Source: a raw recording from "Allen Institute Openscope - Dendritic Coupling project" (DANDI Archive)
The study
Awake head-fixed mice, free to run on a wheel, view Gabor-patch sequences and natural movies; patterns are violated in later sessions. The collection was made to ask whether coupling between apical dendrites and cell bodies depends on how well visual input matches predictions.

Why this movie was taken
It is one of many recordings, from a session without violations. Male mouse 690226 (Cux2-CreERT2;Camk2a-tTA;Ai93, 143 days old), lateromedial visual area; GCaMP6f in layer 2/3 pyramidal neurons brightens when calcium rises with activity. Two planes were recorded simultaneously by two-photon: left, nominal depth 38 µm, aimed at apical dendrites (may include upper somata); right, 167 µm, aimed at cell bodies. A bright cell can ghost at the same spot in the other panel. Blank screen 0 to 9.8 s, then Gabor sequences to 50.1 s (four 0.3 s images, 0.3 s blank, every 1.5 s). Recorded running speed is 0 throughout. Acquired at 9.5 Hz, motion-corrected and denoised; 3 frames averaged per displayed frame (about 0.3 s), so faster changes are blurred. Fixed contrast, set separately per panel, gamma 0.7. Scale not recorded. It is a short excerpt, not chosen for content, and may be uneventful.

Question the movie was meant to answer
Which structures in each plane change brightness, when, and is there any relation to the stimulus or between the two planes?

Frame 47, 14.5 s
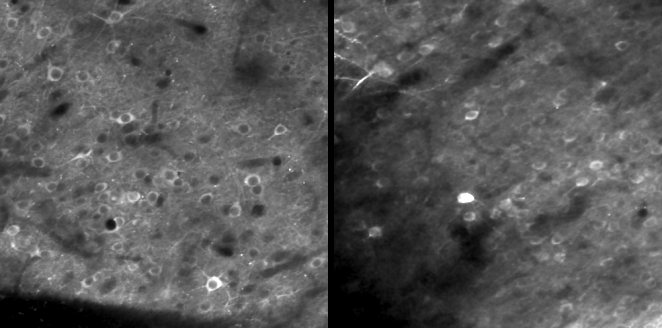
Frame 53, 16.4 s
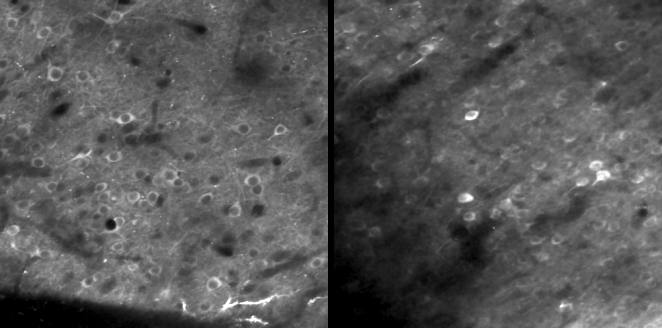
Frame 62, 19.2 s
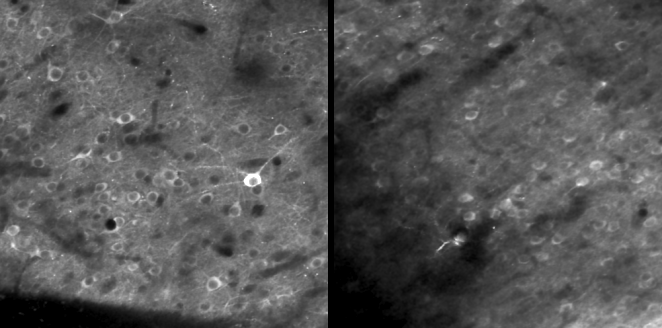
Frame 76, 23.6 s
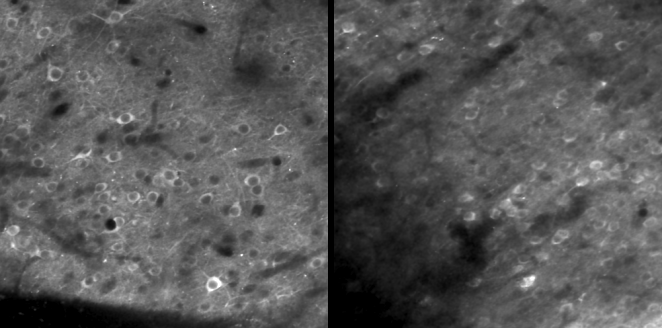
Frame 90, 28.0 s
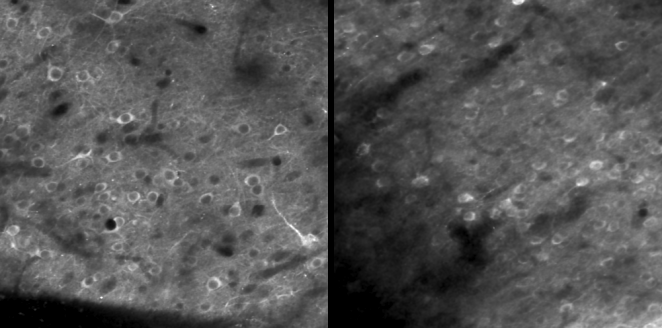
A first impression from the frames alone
A shallow pyramidal neuron quiet under the blank screen is active only after the Gabors begin, with several rises soon after sequence onsets. Seen: the soma shows no flare in the blank period or the first few sequences. It then flares or brightens at about 14.5, 21.4, 24.3, 32.5, 40.0 and 47.6 s. Four of these (14.5, 32.5, 40.0, 47.6 s) are seen about 0.2-0.3 s after onsets at 14.3, 32.3, 39.8 and 47.3 s; the events at 21.4 and 24.3 s are not. Inference: the cell could prefer a particular Gabor orientation or arrangement shown only in some sequences, so averaging over all onsets would hide the response. The cell was picked after the fact, the true rise times are uncertain at 0.3 s sampling, and the blank is short, so chance is a real alternative.

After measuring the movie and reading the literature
Shallow neuron silent on blank, active during Gabors
One upper-layer visual neuron stayed dark in 2 of 2 ten-second blank screens on consecutive days and flared repeatedly while patterned images were shown, but its flares gathered near sequence starts on only 1 of 2 days, so weak visual drive and chance both remain possible.

The test that would settle the idea, sorting responses by sequence orientation and position over the session, cannot be run here; the record lists neither. The test that could be run on a second day, onset locking, came out negative.

The cell is real. A pyramidal-looking soma in the shallow plane, with dendrites that brighten with it, is flat through the 9.8 s blank (largest rise 0.066) and the first 3 Gabor sequences, then peaks near 14.8, 21.4, 22.4, 24.3, 32.8, 40.7, 43.5 and 47.6 s. The image moves at most 0.1 px and the other plane carries about an 11% ghost. Averaging, denoising or excerpting could not create these flares, but 0.3 s averaging blurs their starts.

Silence on the blank repeats. The same cell, found the day before, is silent in that blank too and active in about a third of Gabor frames: 2 of 2 blanks. The evidence is modest. Random sliding of its own activity empties the blank 11% and 26% of the time, jointly 2.9%, or 23% after allowing for 8 comparable cells. It begins 4.7 and about 10 s after the Gabors, while another shallow soma rises within about 0.6 s on both days and makes a better case. The field as a whole is more active on the blank.

Timing within the sequence is on 1 of 2 days. In the main movie 9 of 11 starts fall 0.15-0.45 s after onset at one setting; p is below 0.05 in 8 of 15 settings (median 0.034, range below 0.001 to 0.44), 0.065 in the weighted test, and 0.02 as the best of 5 left-plane cells. A clock shift of 0.3 s empties the window. The day before, 0 of 15 settings reach 0.05, and activity fills runs of 5 and 6 successive sequences (p 0.002), as slow bouts would. Low power, and Gabor locations that the predecessor study redrew daily, keep that negative from being final. The 32.8 s event belongs to a shallow-plane burst, and the 14.5 s event coincides with high deep-plane activity.

The nearest paper I opened is the predecessor V1 data descriptor (PMC10192216), which reports Gabor-sequence and onset responses; superficial V1 cells responding sparsely is also known. I found no paper on this LM dataset. What is left as new is one example cell. I judge it ordinary sparse activity, perhaps partly visual; cause, tuning and mechanism are untested.

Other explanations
1. Spontaneous slow bouts, grouped by chance and picked after the fact (about 40%). For: runs of active sequences the day before; in the all-cell survey the cell's phase p is 0.02, first of 5 left-plane regions with at least 6 events, and 4 of 30 regions across movies reach p<0.05 against 1.5 expected, none in the main movie p<0.01; blank silence is common (10 of 32 left and 16 of 66 right regions in the main movie; 10 of 20 regions in another mouse under a looser rule). Against: silence in 2 of 2 blanks; main-movie clustering.
2. Network or arousal fluctuation (5-10%). For: at 32.8 s many shallow processes brighten together (active-pixel index 168 against a Gabor mean of 22). At 14.5 s the deep plane is also high (118 against 41). Against: overall correlation with the shallow plane 0.21 (circular-shift p 0.10), with the deep plane 0.02; running 0; pupil not available.
3. General switch-on by Gabors: not supported; active pixels are higher in the blank in both planes (35.8 vs 21.6; 61.3 vs 40.6).
4. Slow recruitment after the blank: fits the lag, untested.
5. Motion, crosstalk: rejected. Averaging, denoising and excerpting cannot make the flares, but the 3-frame average and denoising can blur rise times, and a 50 s excerpt with one 9.8 s blank can produce apparent silence by chance.

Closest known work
Nearest: PMC10192216 (opened by passages). Same: 1.5 s A-B-C-D-gray Gabor sequences, many somata and dendrites respond, including at stimulus onset; mean orientation drawn from four per sequence. Differs: V1, other mice, averages. Left as new: one LM cell, 2 days, no established tuning.
PMC10860604 (opened by passages): same V1 study, pattern-violation responses over days.
PMC7092962 (opened by passages): about half of superficial layer 2/3 V1 neurons respond to gratings; imaged from 150 um.
PMC10068292 (opened by passages): superficial V1 layer 2/3 cells respond less robustly than deep ones.
PMC10849505 (abstract only): superficial V1 activity reflecting learned sequence timing; not tested here.

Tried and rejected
- Phase locking, 15 settings: p<0.05 in 8 of 15 in the main movie, 0 of 15 the day before. Clock shifts of 0.15-0.3 s weaken or abolish it.
- Windows of 30 frames during Gabors with no activity: 0 of 99 in the main movie but 12 of 99 the day before, so blank-length silences do occur during Gabors.
- Run structure: 9 of 27 sequences active in 6 runs in the main movie (p 0.57); 12 of 27 in 3 runs the day before (p 0.002).
- All-region phase survey: no main-movie region below p 0.01 (the run crashed on the fourth movie, a check reran it and found too few events).
- Power: with 9 events, 5 locked would be detected 42% of the time and 7 locked 91%, so the negative day is not decisive.
- Positive control: a shallow soma at x 97, y 141 rises at 10.4 and 10.1 s, within about 0.6 s of the first Gabor, on 2 of 2 days, after some slow drift. Its joint blank-silence chance (0.007) is lower than the target's (0.029): the target is not the best example.

